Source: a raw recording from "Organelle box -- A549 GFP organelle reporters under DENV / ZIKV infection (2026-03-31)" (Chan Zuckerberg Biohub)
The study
Live A549 human lung adenocarcinoma cells, each well carrying one GFP-tagged organelle marker, were imaged in 3D every 6 h on a spinning-disk confocal in two uninfected wells, one Dengue virus well and one Zika virus well. The collection lets organelle and cell appearance be compared across these conditions.

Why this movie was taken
It is one of 9 fields from the Zika well (D1) with this marker; fields may overlap and are not independent replicates. It was not chosen for what it shows. Left panel: GFP-tagged SEC61B, marking the endoplasmic reticulum, as a maximum projection that may not span the whole cell depth, shown with gamma 0.7; the brightest parts can saturate. Right panel: label-free phase of the same field, one plane, reconstructed from brightfield. Scale 0.352 µm per pixel. There are only 4 frames, at 0, 6, 12 and 18 h after the first; filming began a few hours after virus was added, dose not given. No channel reports which cells are infected. Cells can move, divide or detach unseen between frames. Contrast is fixed; bleaching, drift and focus are not corrected.

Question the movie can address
What, if anything, happens to the SEC61B signal and to the cells' number, shape and position over 18 h in a Zika-exposed well, and does it differ from uninfected or Dengue wells?

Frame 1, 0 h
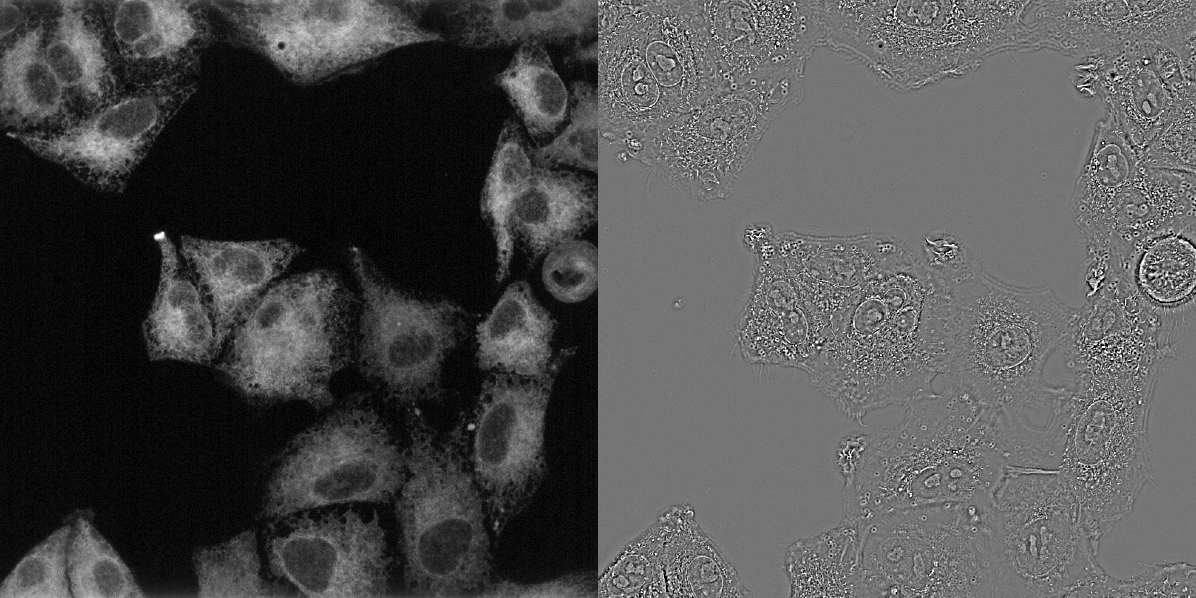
These A549 lung epithelial cells carry GFP on SEC61B, a subunit of the Sec61 channel through which ribosomes thread new membrane and secretory proteins into the endoplasmic reticulum (ER). The signal therefore traces an ER continuous from the nuclear envelope to the cell periphery. Zika virus depends on this organelle: in other work, its polyprotein is made at the ER, its RNA is copied in pockets of ER membrane, and new particles bud into the lumen. Infected cells often gather ER into dense masses beside the nucleus. The movie can test whether such remodelling, or cell loss, appears here.

A few hours after virus was added, most cells look well spread and structurally intact. The ER is dense around the nuclei, which it outlines as rims, and loosens into a lacy network toward the edges; in phase, some thin lamellae reach beyond the obvious ER. Cells sit in islands bordering open substrate, so they have room to migrate. One round cell at the right margin, with ER excluded from its centre and fine fibres around it, is probably in mitosis, though rounding before detachment is possible. SEC61B brightness varies between cells, probably through expression and thickness, and does not identify infection. No clear juxtanuclear ER mass stands out yet.

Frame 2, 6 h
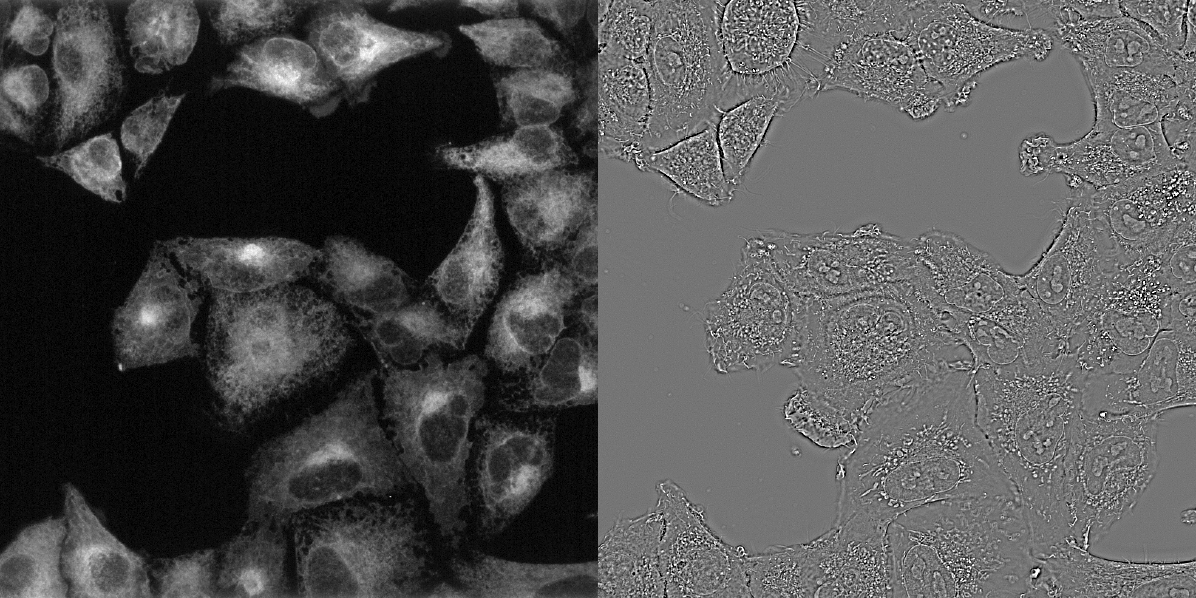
Several cells have begun gathering part of their ER into a SEC61B-bright patch beside the nucleus, which was not evident at 0 h. The patch is already compact in two cells at the left edge of the central island, and forms broader, still diffuse caps in several below and to its right. This fits the Zika remodelling known from other work, in which ER clusters packed with replication compartments collect near the nucleus [PMC10754076]. Many nuclei facing a patch are notched, but uninfected A549 cells in this collection have equally lobed nuclei with ER crowded into the notch, so the notch itself is not a sign of infection. What sets these cells apart is that a small part of the ER shines well above the rest, and even that is only a modest departure so far. Local cell thickening could contribute, and infection is not reported. Neighbours keep a lacy, more even ER, as asynchronous infection would produce.

The cells remain attached, and roughly ten more of them occupy the field, through migration, division or both. Two small cells meet along a straight border at the lower rim of the upper-left island, where one larger cell lay at 0 h, so they are probably daughters of a division that went unseen. The round cell at the right margin is no longer there, and its fate is unknown. Another, at the upper left, has rounded up with fibres at its edge; folded membrane like a nuclear rim is still traceable at one side, so it may be about to divide, recovering from division or simply retracting. No widespread cell loss appears.

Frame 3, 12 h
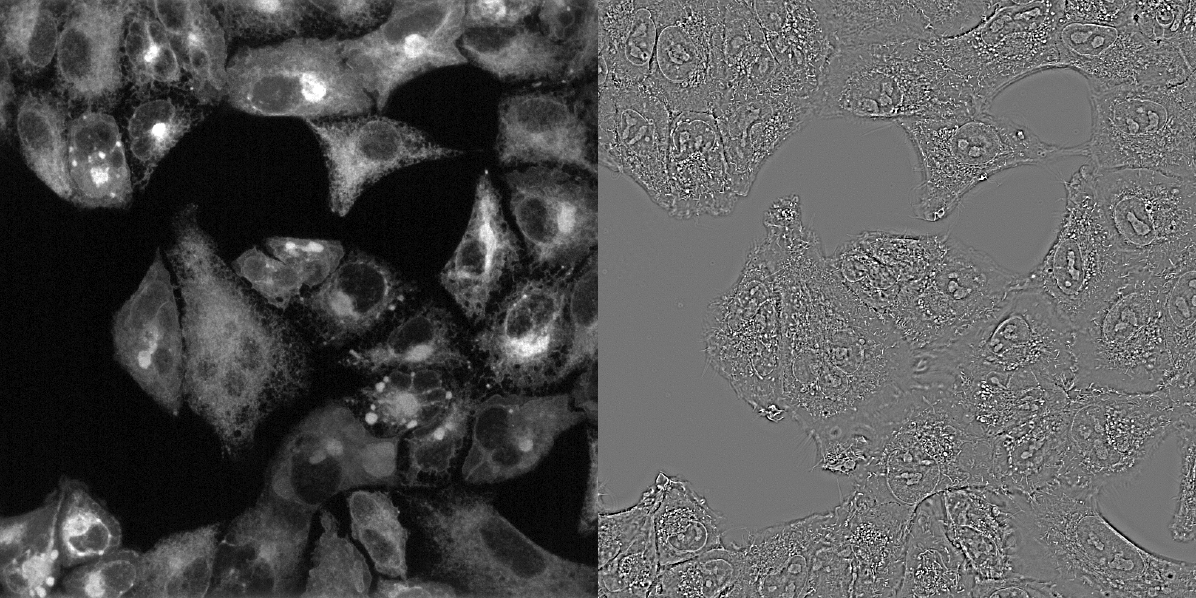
The ER remodelling has spread and sharpened: patches that were mostly diffuse at 6 h are now compact, SEC61B-bright bodies beside the nucleus in many more cells, including both upper islands. Separate bright bodies in the field have roughly doubled since 6 h. In the central island, one mass fills a notch in its nucleus while the ER elsewhere in that cell looks sparse, suggesting membrane has been drawn inward. Other cells carry several rounded globules as well, notably one below the central island and one at upper left. In live imaging of Zika infection, ER clusters arise at several sites and then converge on a perinuclear mass [PMC10754076], so scattered globules around a central body fit an intermediate stage. Uninfected fields at this time have almost no such bodies although they carry the same marker, which makes spontaneous stacking by the tag unlikely; a Dengue field has about as many, so the response is not peculiar to Zika. Virus-induced ER stress could still make similar whorls.

A neighbouring cell holds broad, smooth, evenly labelled bodies up to about 12 µm across, unlike the granular masses, so the ER is being reorganised in more than one way.

The response remains uneven. A triangular cell between the islands and the large cell at left keep an even, lacy ER, perhaps because they are uninfected or at an earlier stage.

The cells remain attached and spread, continuing to shift and fill gaps. Two small adjacent cells in the central island may be daughters, but no division was seen.

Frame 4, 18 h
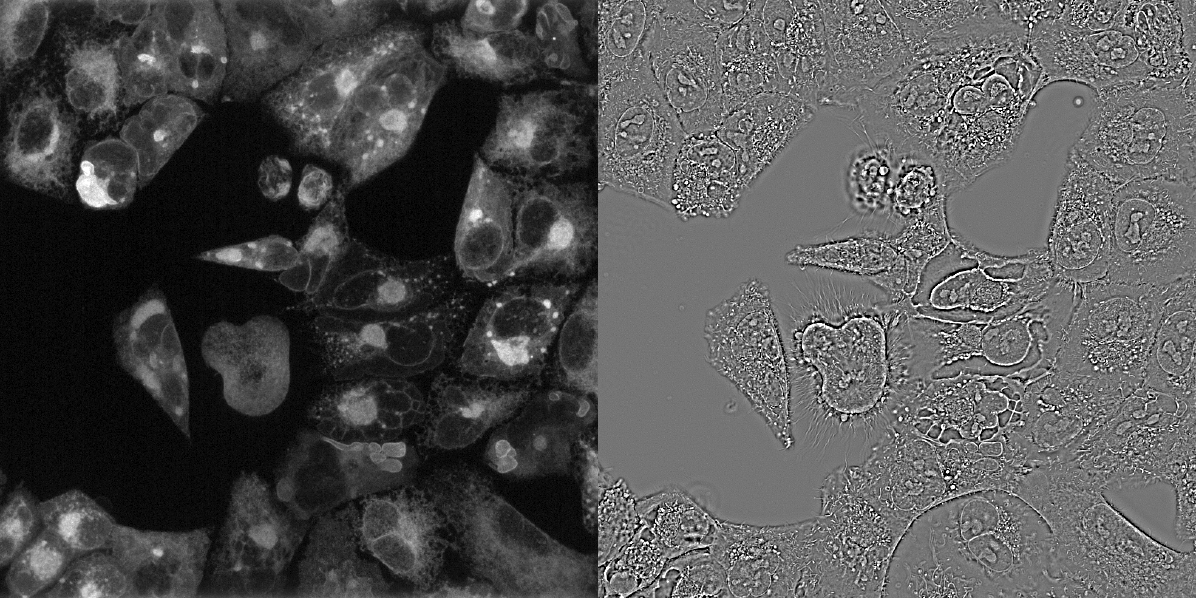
ER reorganisation has advanced in many cells, and some are now vacuolating or losing their spread shape. In two central cells, a rounded SEC61B-dense mass abuts or notches the nucleus while the periphery keeps only faint membrane and scattered puncta, so the network has probably condensed inward and perhaps fragmented. In phase, smooth, sharply bordered clear spaces now flank the nuclei of both cells. Just below them, a third cell is packed with clear chambers walled by thin ER membrane around its dense mass, and clear spaces also lie beside the nuclei in the upper central group. Vacuolation is therefore spreading through several cells. Extensive ER-derived vacuoles ending in paraptosis-like death are known from Zika infection [PMC6971992], so late infection is a good fit. A cell with similar clear spaces in a Dengue field shows that the change is not unique to Zika, and general stress remains possible.

The cell beneath the vacuolated one now carries a cluster of smooth, bright-rimmed chambers several micrometres long. They may be dilated ER or blebs wrapped in ER; uninfected fields show none.

The large left cell that kept an even ER has retracted, leaving radial fibres on the substrate. Its diffuse ER without a clear nuclear rim could mean mitotic entry or detachment. The triangular cell is no longer recognisable; two small round cells nearby, granular and blebbed in phase with ER broken by dark holes, are more probably dying than daughters, although either is possible.

Open space has widened around the left cells, mainly through retraction, and the ER-covered area of the field has stopped growing, without wholesale loss. Some lower and upper-left cells still keep a lacy ER.

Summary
SEC61B sits in the channel that threads new proteins into the ER, so its GFP signal follows this continuous membrane network. Zika virus is known from other work to translate, replicate and assemble there. At 0 h, a few hours after virus was added, most A549 cells had nuclear rims and a lacy peripheral ER, with no clear juxtanuclear mass. By 6 h several cells had gathered ER beside the nucleus, compactly in two and diffusely in the rest. By 12 h many more had compact bodies or rounded globules, while some neighbours kept an even network. By 18 h some peripheries had thinned to faint membrane and puncta, clear vacuole-like spaces had opened in several cells, one cell carried bright-rimmed chambers, and others had retracted or rounded. The stepwise, uneven course fits asynchronous infection that converts ER into replication membranes and later disrupts it. Infection itself was not measured. Cells kept migrating and probably dividing, with no wholesale loss.

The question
The SEC61B signal is redistributed rather than simply gained or lost. Compact bright bodies (bodies, not cells) in this field number about 2, 14, 33 and 50 at 0, 6, 12 and 18 h; the two at 0 h are a cell tip and the round cell, not juxtanuclear masses. A second field of the same Zika well follows the same course (7, 14, 31, 64). Three fields from two uninfected wells stay at 0–6 throughout, with lacy ER and lobed nuclei, so nuclear notches alone mean little. The difference from uninfected wells is therefore clear by 12 h and only modest at 6 h. A Dengue field responds much like Zika (4, 8, 36, 47), with compact masses and at least one cell with clear spaces, so nothing here sets Zika firmly apart from Dengue. Cell-covered area rises to 12 h in every field compared; here it then levels off (about 62% to 60%) while uninfected fields keep filling, but one field of moving cells cannot show slowed growth. Six-hour gaps prevent most cells from being followed securely. With one well per virus and no infection reporter, the link to infection is strong circumstantially but not proven.

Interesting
1. The masses progress from diffuse patches to rounded bodies. They could be the perinuclear replication compartments that Zika and Dengue build by converging ER clusters [PMC10754076], or stress-induced ER whorls, which recruit SEC61B; raising SEC61B alone did not promote whorls in other work [PMC8026990]. The near absence of masses in uninfected fields also argues against the tag alone. I am confident of the change and of its link to the virus wells, not of its ultrastructure. Staining for viral NS3 and double-stranded RNA with correlative electron microscopy would separate these.

2. At 18 h, scattered puncta accompany sparse peripheral ER in central and upper cells. The network may have fragmented, or the puncta may be small ER clusters that have not converged. ER-phagy is less likely, because the Zika protease is reported to cleave the ER-phagy receptor FAM134B [PMC6971992]; continuity below the resolution limit is also possible. Confidence is moderate for sparse membrane and low for its cause. Photobleaching recovery and LC3 or LAMP1 co-imaging would test this.

3. The vacuolated cell at 18 h lies where a cell packed with bright globules lay at 12 h, and that earlier cell already had dark compartments walled by thin ER, which may be nuclear lobes or early vacuoles. If it is the same cell, globules and swelling may overlap, as in the paraptosis-like death described for Zika [PMC6971992]. Confidence is low. Imaging every 10–15 min with a luminal ER marker, a viral reporter and a death dye would test this order.

